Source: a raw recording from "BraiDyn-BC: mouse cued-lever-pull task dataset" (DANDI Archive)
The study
25 water-restricted, head-fixed mice were trained over 15 sessions to pull a lever with the right forelimb within 1 s of a tone and hold it for a water drop, while the dorsal cortex was imaged. The collection was made to relate cortex-wide activity to movement and to behavioural change during learning.

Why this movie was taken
It is one excerpt of many, not chosen for its content: training day 12, awake female VG1-GC#122 (VGluT1-Cre::Ai162, 172 days old). GCaMP6s in excitatory neurons reports population calcium through the intact skull, not single cells. Left panel: blue-excited fluorescence, fixed contrast. Right panel: blue minus violet dF/F against each pixel's 25th percentile in this clip, -6.4% (black) to +32.6% (white); brighter = more active, but some blood-flow signal remains on vessels. Olfactory bulbs top, visual cortex bottom, left hemisphere left. 199 frames, 0 to 59.4 s, about 0.3 s apart, each averaging 9 raw frames, so faster events are blurred. Scale not recorded. Tones (0.2 s): 3.9, 28.2 s, each followed by a successful pull; water: 4.5, 28.7 s. Longest pulling bouts: 4.5-9.5, 28.7-32.8 s, with licking; many shorter bouts occur between and after.

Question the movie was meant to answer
Does dorsal cortical activity change around tones, pulls, licks, water and body movement, and if so where and when?

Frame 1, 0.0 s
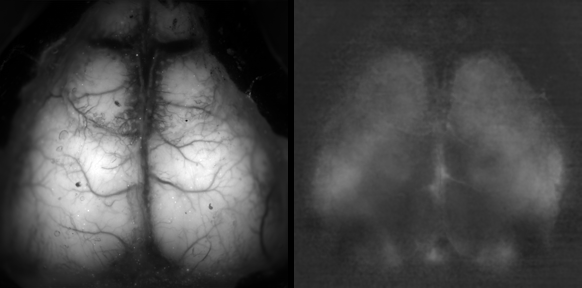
The dorsal cortex of an awake, trained mouse is already moderately active nearly 4 s before the first tone. Its excitatory neurons carry GCaMP6s, which brightens when spiking lets calcium in; each patch pools many cells and their processes, and the indicator's slow decay stretches brief bursts. Frontal motor areas plan and drive forelimb and tongue movements, the somatosensory areas behind and beside them receive touch and body feedback, and retrosplenial and visual cortex lie further back. Callosal fibres and shared thalamic and neuromodulatory input tend to couple the hemispheres. The left hemisphere mainly controls the right, lever-pulling forelimb, so the experiment can ask whether tone, pull, licking and water recruit distinct areas or a broad shared state.

Now the dF/F is modestly raised over both frontal cortices (about 7%) and stronger in both lateral somatosensory regions (about 12%), probably including whisker or face territory, with weaker patches at the posterior edge. Medial parietal cortex stays near baseline. A lever pull and a lick contact are recorded at this moment, so the roughly symmetric pattern probably belongs to an uncued pull-and-lick action; whisking or arousal may add to it, and one frame cannot separate these. The bright midline streak and its side branch follow the sagittal sinus and a draining vein, so they are better read as residual blood signal than as spiking.

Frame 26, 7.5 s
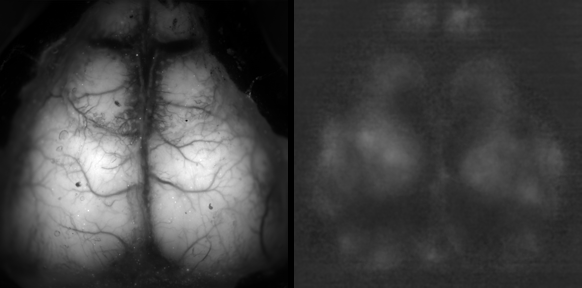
The cortex moves from a quiet state into a strong, movement-related activation and then largely relaxes, although pulling continues. After the opening action most areas sink below baseline by 1.5 s while the olfactory bulbs stay raised. From about 2 s until the tone both medial limb areas sit near the display floor while medial frontal cortex rises to 4-9%. No pull or lick is recorded then, so the limbs are probably still, giving limb cortex little feedback; whether the animal is also preparing to pull is a guess.

Activation begins in the tone's own frame (3.9-4.2 s), and by 4.2 s frontal and forelimb areas are strong and about equal on both sides. Licking starts at 4.2 s, and the listed pull and water come at 4.5 s, so water did not start the rise; the tone, expectation or the first movement could have, and blood or motion signal on the sinus jumps at the same time. Once the pull is under way a left bias appears, with medial limb cortex at about 25% on the left and 15% on the right at 5.1 s. That side is opposite the pulling forelimb and fits limb command and feedback.

Frontal activity fades first; both limb areas persist at 6.3 s and are weak by 7.5 s. The population signal therefore favours the onset of the bout over steady pulling, with GCaMP6s decay probably smoothing the fall.

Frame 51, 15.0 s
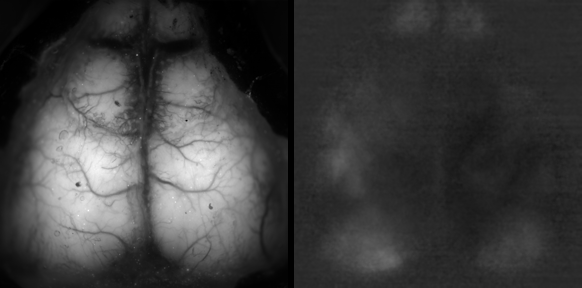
Somatosensory cortex is recruited again without a new tone or water drop, then falls quiet while visual cortex stays active. Late in the long bout, excitatory populations in lateral, probably face or whisker, areas surge to a left-biased peak (about 20% left, 10-12% right at 9.0-9.3 s) with the olfactory bulbs at their highest so far, just as licking and pulling end. By 9.9 s both medial limb areas are strong while frontal cortex has faded. This limb activity is more symmetric than that at 5.1 s, so it probably reflects lever release, posture change or whole-body movement rather than right-forelimb command alone. It also weakens my earlier reading that activity mainly favours bout onset.

At 11.4 s the activation is broad and includes visual cortex. A short uncued pull with licking at 11.1-11.5 s accompanies it, so that action is the likely cause; the bright sinus there is probably blood or motion signal. Somatosensory activity then collapses, lowest in the limb areas at 13.2-13.5 s, and returns only weakly with another short pull at 13.7-14.1 s. Visual cortex remains raised, right-biased at 12.6 s and left-biased at 15.0 s, so the regions are not locked into one shared state. What drives it, whether visual input or spontaneous activity, is unknown.

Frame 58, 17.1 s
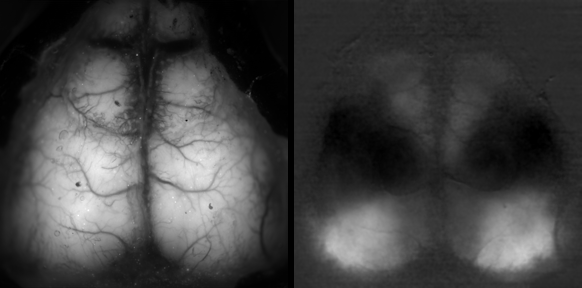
Dorsal cortex passes through two opposite patterns within 2 s, the first around a short uncued pull. By 15.3 s, excitatory populations in both frontal cortices and both lateral somatosensory areas are strongly active while the medial limb areas sit below baseline. Licking has been going on since 13.7 s and the lever is pulled at 15.6 s, so this frontal-face pattern comes just before the pull; whisking may contribute. The limb areas then fill in, peaking at 15.9 s (about 7-11%) while face-region activity halves, an order that fits motor command and face movement followed by limb feedback. By 16.2 s both are fading.

Somatosensory cortex then sinks below its quiet level on both sides by 16.8 s, probably as sensory feedback and recurrent drive fall, although residual blood signal may deepen the dip. By 17.1 s both visual cortices have risen sharply to about 20%, with weak medial frontal activity and no pull or lick recorded. Because visual cortex was near baseline just before, this is a new event, not the earlier activity persisting. Its speed and symmetry suggest shared visual or thalamic drive, or an internal state change; its source remains unknown.

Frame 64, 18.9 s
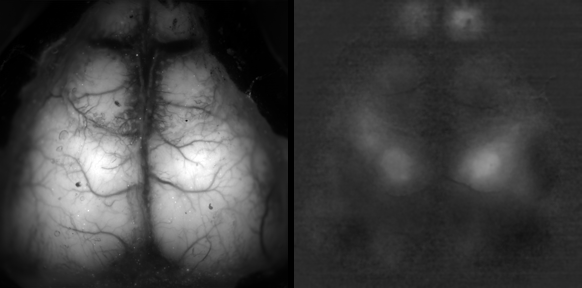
The visual event turns out to be the leading edge of a wider cortical activation around an uncued pull bout (17.5-18.4 s), with licking from 17.7 s. By 17.4 s visual cortex peaks at about 30%, strongest on the left, and excitatory populations in both frontal cortices and lateral, probably whisker or face, areas have joined it. Visual cortex had risen a frame earlier, before the lever moved, so its rise is not feedback from this pull; arousal or a preparatory drive could explain both. The limb areas stay suppressed as the bout starts, as they did at 15.3 s.

The activation fades by 18.0 s while pulling continues, quickly for a slow indicator, so spiking must have dropped sharply, perhaps with some residual blood signal steepening the fall. Limb cortex then takes over: a left anterolateral spot, probably forelimb and opposite the pulling limb, and a right medial spot appear at 18.3 s, and both medial limb areas are active by 18.9 s, more on the right. The later, right-sided part outlasts the bout, so it probably includes limb bracing or a small posture adjustment.

The olfactory bulbs also rise from 18.3 s, stronger on the right, perhaps as sniffing drives VGluT1-expressing mitral and tufted cells.

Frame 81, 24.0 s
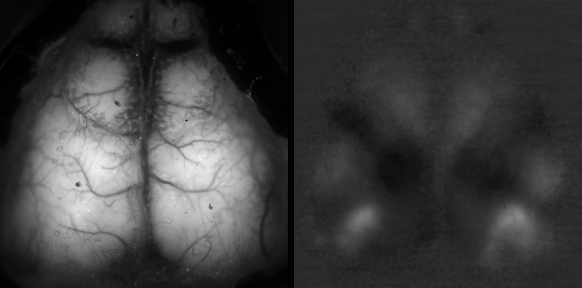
Cortical excitatory populations swing between broad quiet and modest activation around two short uncued pulls. By 19.8 s most of dorsal cortex drops below baseline, leaving only a faint right limb focus. The olfactory bulbs stay raised and fade later, so they are not simply following cortex.

Left lateral and left medial frontal cortex recover first, at 20.1 s. At 20.4 s both frontal cortices are active (7-10%) with lateral cortex raised almost only on the left, as the lever is pulled (20.3-20.5 s) and licking starts; the left lead fits action of the right forelimb. This fades by 20.7 s, and somatosensory cortex sinks again at 21.6 s, most deeply on the left, although licking continues. A wider activation at 21.9-22.2 s goes with the second pull (21.8-22.1 s) and fades by 23.1 s. The dips suggest reduced spiking rather than proving active inhibition, and residual blood signal may deepen them.

At 23.7-24.0 s a narrow arc in each visual region becomes active (10-12%) while the centre stays near baseline, with weak medial frontal activity and suppressed limb areas. The arcs probably lie in higher visual areas around primary cortex. They cover about a tenth of the area active at 17.1 s at half its amplitude, so the two events resemble each other only partly.

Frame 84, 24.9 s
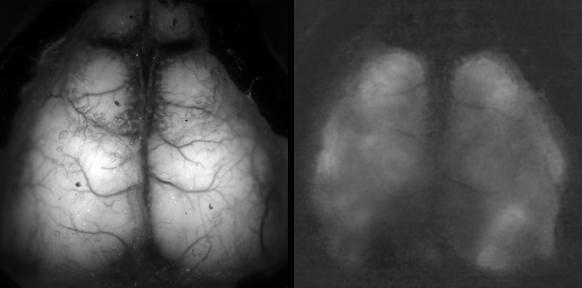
The visual arcs at 24.0 s give way within one frame to the broadest cortical activation so far, as an uncued pull (24.4-24.9 s) with licking begins. By 24.3 s excitatory populations are strongly active in both frontal and lateral somatosensory cortices (24-28%), and most intensely in right visual cortex. The limb areas also rise from below baseline but lag their neighbours, while the olfactory bulbs do not join.

This repeats the order at 17.1-17.4 s, visual first, then frontal and lateral as the lever moves, so the sequence probably belongs to the start of some self-initiated pulls, with arousal or preparation driving the early visual part. An abnormal hypersynchronous discharge is less likely: in affected GCaMP6 lines such events are usually largest anterolaterally and weaker in visual cortex (PMC5604087), whereas this one peaks in visual cortex and coincides with an action. Imaging alone cannot exclude it.

The activation falls quickly by 24.9 s as the pull ends, leaving frontal, lateral and right visual remnants while left visual cortex nears baseline. Weak patches persist in both limb areas, clearer on the left, opposite the pulling forelimb.

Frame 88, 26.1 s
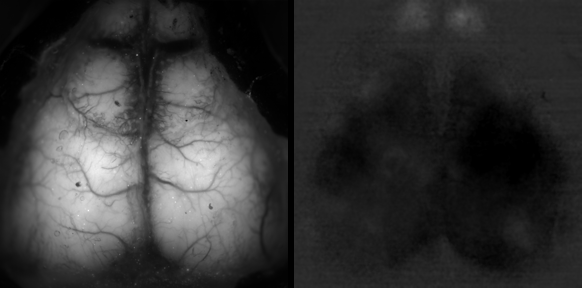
The cortex falls from the tail of the 24.3 s event into broad quiet, while the olfactory bulbs become active. Frontal, lateral and right visual populations fade first, and the left medial limb area holds out longest, still a weak focus at 25.5 s, perhaps from right-limb feedback. By 26.1 s right somatosensory cortex, mainly limb and neighbouring territory, is far below baseline, with a smaller dip in left lateral cortex. Pulling and licking have stopped and none is recorded here, so loss of tonic spiking as feedback stops is the likely cause, but incompletely corrected blood volume, which rises a second or two after strong activation, could deepen it.

The bulbs rise from 25.2 s, right side first and stronger, so they do join, about 0.9 s after the cortical peak. The same lag, then broad quiet with the bulbs still raised, followed the 17.4 s peak. Both sequences surrounded a pull with licking, so the bulb rise may reflect sniffing as the action ends, though breathing was not shown.

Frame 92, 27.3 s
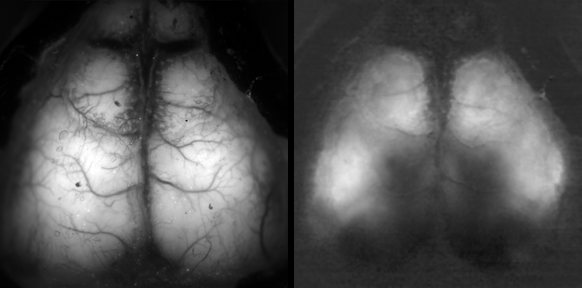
Dorsal cortex stays quiet for about half a second more, then frontal and lateral somatosensory populations activate together. The suppression spreads on the left at 26.4 s, while retrosplenial cortex flanking the posterior midline is faintly raised relative to its neighbours, too briefly to interpret. The olfactory bulbs fade by 27.0 s.

At 27.0 s left lateral cortex, very low one frame earlier, rises with a small left frontal focus. By 27.3 s both frontal and both lateral, probably whisker or face, areas are strongly active (about 16-27%). The left lead suggests one hemisphere is recruited first, with callosal or shared thalamic drive quickly engaging the other. Limb areas remain comparatively low, and visual cortex, apart from a small right spot at 27.0 s, does not lead. The pattern matches 15.3 s, but no pull or lick has been recorded since 24.9 s and body movement is below half the session average, so neither licking nor a lever action is needed for it.

Whisking or a small face movement remains the likely driver. The activation precedes the tone by 0.9 s, so it is not a tone response; anticipation remains a guess.

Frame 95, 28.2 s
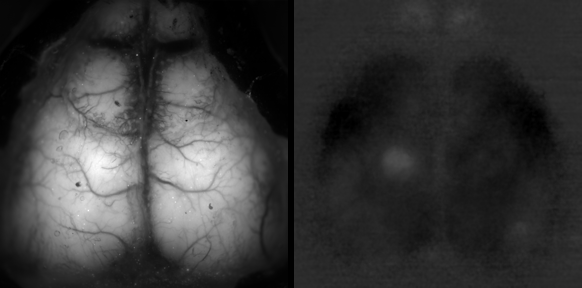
Dorsal cortex drops from strong frontal-lateral activation to broad quiet within 0.9 s, so the second tone arrives at a low point. Excitatory populations fade in frontal and lateral cortex at 27.6 s and are weak by 27.9 s. By 28.2 s both anterolateral regions, probably mouth or face territory, are far below baseline. Spiking has probably fallen as face movement stopped, perhaps with residual blood signal deepening the dip.

The left medial limb area is the exception. It has held at about 4-6% since 27.3 s, and it stands out as a compact focus at 28.2 s because its right partner and its neighbours have fallen away. It is therefore persisting activity, perhaps right-limb feedback or holding, and not a response to the tone.

The olfactory bulbs rise by 27.9 s and stay weakly raised as cortex quiets. Cortical activation followed by bulb activity therefore does not require a visual-first event, though sniffing remains a guess.

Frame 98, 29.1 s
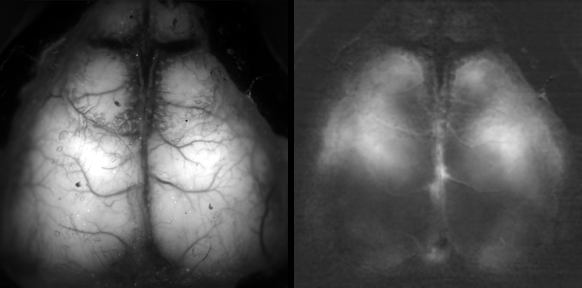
Frontal and somatosensory cortex are recruited on both sides as pulling, licking and reward begin together, about half a second after the tone. At 28.5 s anterolateral cortex is still suppressed and the left limb focus is unchanged at about 4%, so the tone alone has not evoked a broad response. In the first trial activation began in the tone's own frame, before the listed pull, so that early rise is not a fixed answer to the sound and probably depends on when movement starts or on state.

By 28.8 s excitatory populations in both frontal cortices are active, with a compact right focus, and limb and anterolateral somatosensory areas have joined. Somatosensory cortex then brightens further by 29.1 s, to about 25% in the forelimb areas, while frontal cortex gains less, as if motor drive were followed by growing limb and mouth feedback, though slow GCaMP6s could also build up this way. Unlike at 5.1 s, there is no clear left bias, so licking and whole-body movement probably contribute alongside the right forelimb. Posterior cortex stays mostly near baseline, with only faint visual activity, so this is not the visual-first event.

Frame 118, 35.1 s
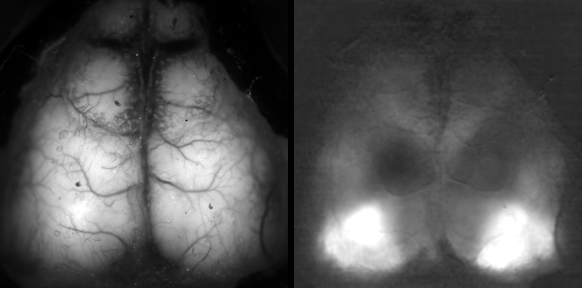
Limb cortex stays active through the reward bout, then gives way to a very strong visual activation. Forelimb areas on both sides peak at 29.4 s (27-29%). At 30.0 s excitatory populations in both limb areas are still high, with the frontal cortices and olfactory bulbs also raised. By 31.2 s this has narrowed to the medial limb areas, stronger on the right until 33.0 s, just after the bout ends. Body movement is the highest so far at 30-32 s, 2.6 times the session average, so the persistence suggests continued limb feedback, not only GCaMP6s decay. The right bias points away from right-forelimb command alone, perhaps to bracing by left limbs or trunk.

By 34.2 s somatosensory cortex is below baseline, deepest on the left, probably as feedback stops, while both visual cortices begin to rise with no pull or lick recorded. They reach 14-19% at 34.8 s and exceed the display range at 35.1 s, as a very short uncued pull (34.9-35.1 s) with a lick is made, with weaker medial frontal and retrosplenial activity and limb areas still low. As at 17.1 s, visual cortex leads a self-initiated pull by several tenths of a second. Preparation, arousal or something seen could drive it; the pull itself cannot have started it.

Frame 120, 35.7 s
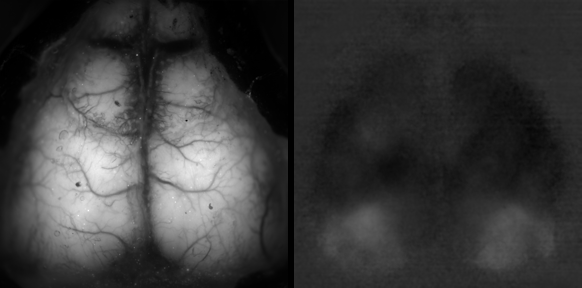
The visual event collapses without spreading, as the very short pull ends. Excitatory populations in both visual cortices drop from beyond the display range to moderate signal by 35.4 s and to a weak, symmetric remnant by 35.7 s, roughly halving or more with each frame. That is fast for GCaMP6s, so spiking probably stopped abruptly after a brief synchronous burst, and blood volume rising after strong activity may steepen the fall.

Frontal and lateral somatosensory cortex show only a weak left-sided patch at 35.4 s, then sink below baseline on both sides, deepest in right lateral and left medial limb cortex. At 17.4 and 24.3 s these areas were recruited within a frame of the visual rise. Those pulls lasted 0.5-0.9 s with sustained licking, whereas this one lasted about 0.2 s with a single brief contact. A visual event, even the strongest so far, can therefore end locally, and broad recruitment may depend on how fully the pull-and-lick action is carried out. The olfactory bulbs have not risen yet, though earlier they lagged by up to 0.9 s.

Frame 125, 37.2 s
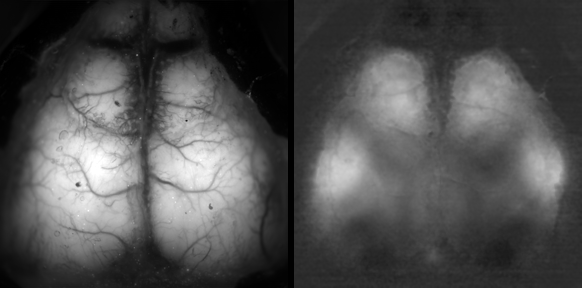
Somatosensory cortex sinks into its deepest, most symmetric quiet so far, then rebounds into frontal and whisker or face activation as another uncued pull and licking begin. By 36.3 s limb and anterolateral areas on both sides lie at or below the display floor, and visual cortex has dipped below baseline too. The deeply suppressed area shrinks about ninefold by 36.6 s, faster than blood volume usually changes, so a shared pause in excitatory spiking is the likelier main cause, as in cortical down states, though withdrawn thalamic drive could also explain it.

Recovery is ordered. Medial frontal and parietal populations rise faintly at 36.6 s; both frontal and lateral, probably barrel, areas are strong by 36.9 s and stronger at 37.2 s. The medial limb areas stay suppressed longest, then return to modest activity, while visual cortex remains low. The lever is pulled at 37.0-37.2 s and licking starts at 37.0 s, so this belongs to a self-initiated action, separate from the earlier visual burst. Limb cortex was also low before the pulls at 4.5, 15.6 and 24.4 s, so quiet limb cortex may mark the still moment before a movement. The olfactory bulbs have not risen, so a bulb response does not follow every visual event.

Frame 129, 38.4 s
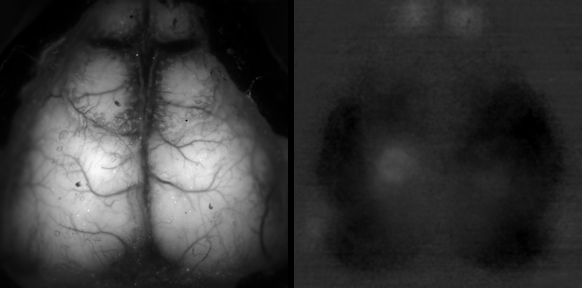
The frontal-face activation drains out of cortex while licking continues, and leaves a small left limb focus with the olfactory bulbs rising behind it. By 37.5 s the lateral, probably barrel, populations have lost most of their signal while both medial limb areas hold theirs, so the balance shifts toward the limb representation. Frontal cortex fades by 38.1 s, and lateral cortex is far below baseline on both sides by 38.4 s. Lick contacts last until 38.6 s, so this activation marks the start of the pull-and-lick action rather than its upkeep. The left focus barely changes over the last step, which suggests continued local spiking, perhaps from right-limb feedback, rather than GCaMP6s decay alone.

The same sequence ran from 27.3 to 28.2 s. Since no tone occurs now, the left focus at 28.2 s needs no tone to explain it. The bulbs rise faintly by 37.8 s and clearly by 38.1 s, about 0.9 s after frontal-lateral activation, as at 24.3 s; they stayed low after the isolated visual burst. Bulb activity therefore seems tied to frontal-lateral recruitment, perhaps through whisking followed by sniffing.

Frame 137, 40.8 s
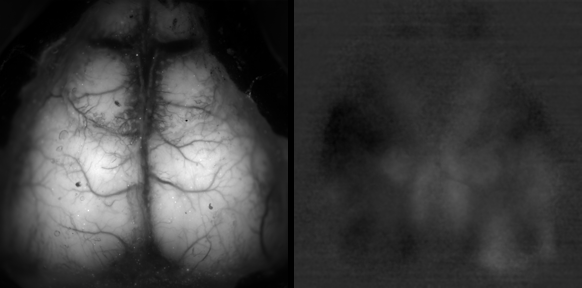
Limb cortex becomes the main active region around a brief uncued pull at 38.6 s, then yields to a weak posterior-medial pattern. The left limb focus left over at 38.4 s strengthens first, at 38.7 s, just as the right forelimb moves the lever; the opposite hemisphere leading fits its command and feedback. By 39.3 s excitatory populations in both limb areas are strong, the right patch broader and extending anterolaterally, probably into forelimb territory, while frontal cortex is only weakly active. The spread to both sides probably reflects release or a small posture change, since overall body movement stays below the session average. The signal fades gradually from 39.6 s, as lateral cortex falls below baseline, first on the left and on both sides by 40.5 s.

The olfactory bulbs stay raised until 39.6 s, long after frontal-lateral activity ended, so my link to that recruitment was too narrow; sniffing may accompany limb movement too.

A small right visual patch persists from 39.6 s. At 40.8 s retrosplenial cortex rises on both sides of the midline, with faint right medial frontal signal, perhaps a shift toward a medial network as limb feedback wanes.

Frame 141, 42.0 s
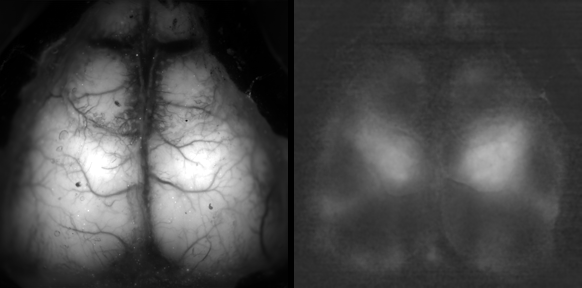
Dorsal cortex jumps from near-quiet to broad activation within one frame, then hands activity to the limb areas, as an uncued pull (41.2-42.5 s) and a long run of licking start. By 41.1 s excitatory populations are strongly active in frontal and lateral, probably barrel, cortex on both sides (up to 28%) and in right visual cortex, while the medial limb areas lag. The spread resembles 24.3 s, which also fell on the start of a pull with licking, so launching this action, with whisking and arousal, is the likely driver. Abnormal synchrony is less likely but not excluded.

Lateral cortex weakens and the limb areas fill in at 41.4 s. Frontal signal drops by 41.7 s, yet both limb areas strengthen through 42.0 s, the right more. That rise amid falling neighbours indicates fresh spiking, probably from bilateral limb feedback while the lever is held. The olfactory bulbs are weakly raised by 42.0 s, again about 0.9 s after the frontal-lateral peak.

The faint retrosplenial rise at 40.8 s may have been an early stage of this event rather than the settled medial network I suggested.

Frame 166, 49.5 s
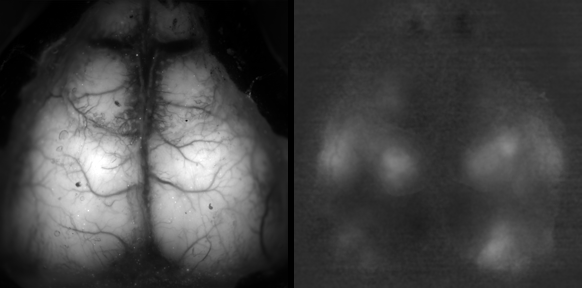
Limb cortex stays engaged for about 3 s, then switches off and is recruited twice more by short uncued pulls, while right visual cortex follows its own course. Excitatory populations in both limb areas remain strong at 43.2 s with frontal cortex quiet, although the first pull ended at 42.5 s; body movement at 42-44 s is about twice the session average and licking continues, so body feedback is the likely source. A second pull (43.8-44.3 s) adds lateral and frontal activity by 44.4 s, slightly more on the left; the bright sinus there is probably blood or motion signal. The olfactory bulbs peak at 43.2-43.5 s, which fits sniffing during body movement.

Most areas are weak by 45.6 s. Limb activity returns after the pull at 46.0-46.2 s, peaking near 46.8 s and stronger on the right, falls below baseline at 48.3 s, then returns after the pull at 48.7-49.0 s, peaking near 49.2 s. By 49.5 s it leaves a compact left focus and lateral, probably whisker, activity, while the bulbs dip.

Right visual cortex is active at 47.1, 48.3 and 49.5 s, whether limb cortex is high or low, so it does not follow the pulls. Left-eye input could explain the bias, but so could spontaneous activity.

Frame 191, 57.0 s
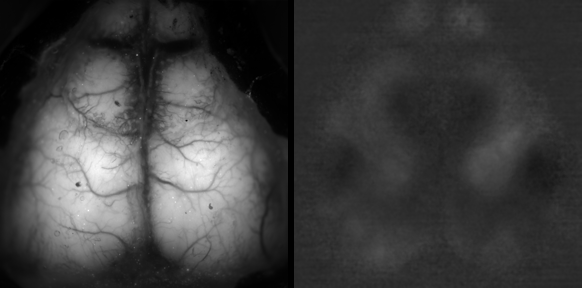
Excitatory populations in limb and face cortex keep trading places, with two broad activations that build just before uncued pulls. At 50.7 s both lateral, probably face or whisker, areas are far below baseline while faint limb and right visual foci remain, and the animal is almost motionless. Medial frontal and lateral cortex rise from 51.0 s, before the lever moves; frontal, lateral, visual and limb cortex are all active at 51.9 s during the pull and licking (51.7-52.3 s), then both limb areas and both visual cortices dominate at 53.4 s. By 54.6 s the limb areas dip slightly below baseline while frontal and lateral cortex are active again, nearly a second before the next pull. Preparation or whisking could explain this early frontal-face rise; competition between areas is a guess.

Limb and visual cortex rising together at 53.4 s shows that strong bilateral visual activity does not require limb quiet.

The second broad, frontally weighted rise peaks at 55.5-55.8 s as the pull and licking start (55.5-56.3 s). It coincides with a bright sinus, so blood or motion signal may inflate it. By 57.0 s cortex is mostly quiet, with a weak right limb band and raised olfactory bulbs, again trailing frontal activity.

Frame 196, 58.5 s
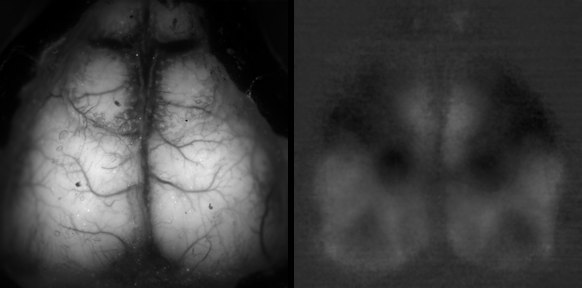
The cortex breaks from quiet into one of the clip's strongest, broadest activations, without a new tone or water drop and with no pull or lick recorded since 56.3 s. A faint left visual patch at 57.3 s precedes a rise in lateral and posterior excitatory populations on both sides at 57.6 s, stronger on the left. By 57.9 s lateral, probably barrel, and outer visual areas reach or exceed the display range, with paired medial frontal foci. The sinus stays below the cortex beside it, favouring calcium over blood signal.

Recruitment is selective: both limb areas and a patch inside each visual region, probably part of primary visual cortex, lag their neighbours. Higher visual, whisker and medial frontal areas may therefore share a drive, such as arousal with whisking, rather than simple visual input. With the event at 27.3 s, this shows that strong activation can occur without lever or lick action; abnormal synchrony remains possible.

Signal falls sharply by 58.5 s, leaving medial frontal and posterior remnants while limb and anterolateral cortex drop below baseline. Spiking there has probably paused, perhaps with blood signal deepening the dip. The bulbs remain only faintly raised.

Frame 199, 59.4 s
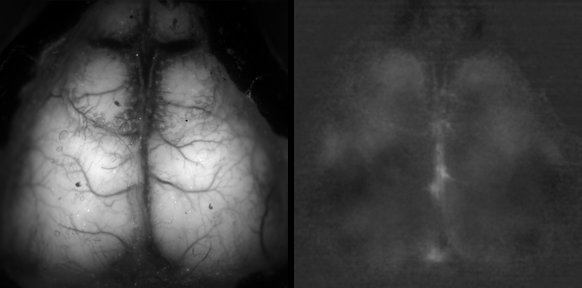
Limb and anterolateral cortex drop into a second deep, symmetric pause, then recover as the clip ends with an uncued pull. At 58.8 s both regions are at or near the display floor, while medial frontal and medial posterior populations keep a fading remnant. The dip lifts substantially by 59.1 s, last in the left limb area and the far anterolateral edges, which is again fast for blood volume and favours a brief drop in excitatory spiking.

A pull and licking start at 59.1 s and last to the end. By 59.4 s frontal and lateral somatosensory cortex are weakly active on both sides, including territory that was just suppressed, while posterior cortex is near baseline. This resembles the rebound after 36.3 s, which also came as a pull began, but is much weaker; the new action is the probable driver.

The sinus and its fine branches brighten abruptly at 59.1 s, as they have at earlier pulls, so movement-linked blood flow or slight brain movement may contribute to the weak rise. The olfactory bulbs slip just below baseline by 59.4 s, so even the strong event at 57.9 s was not followed by a clear bulb response.

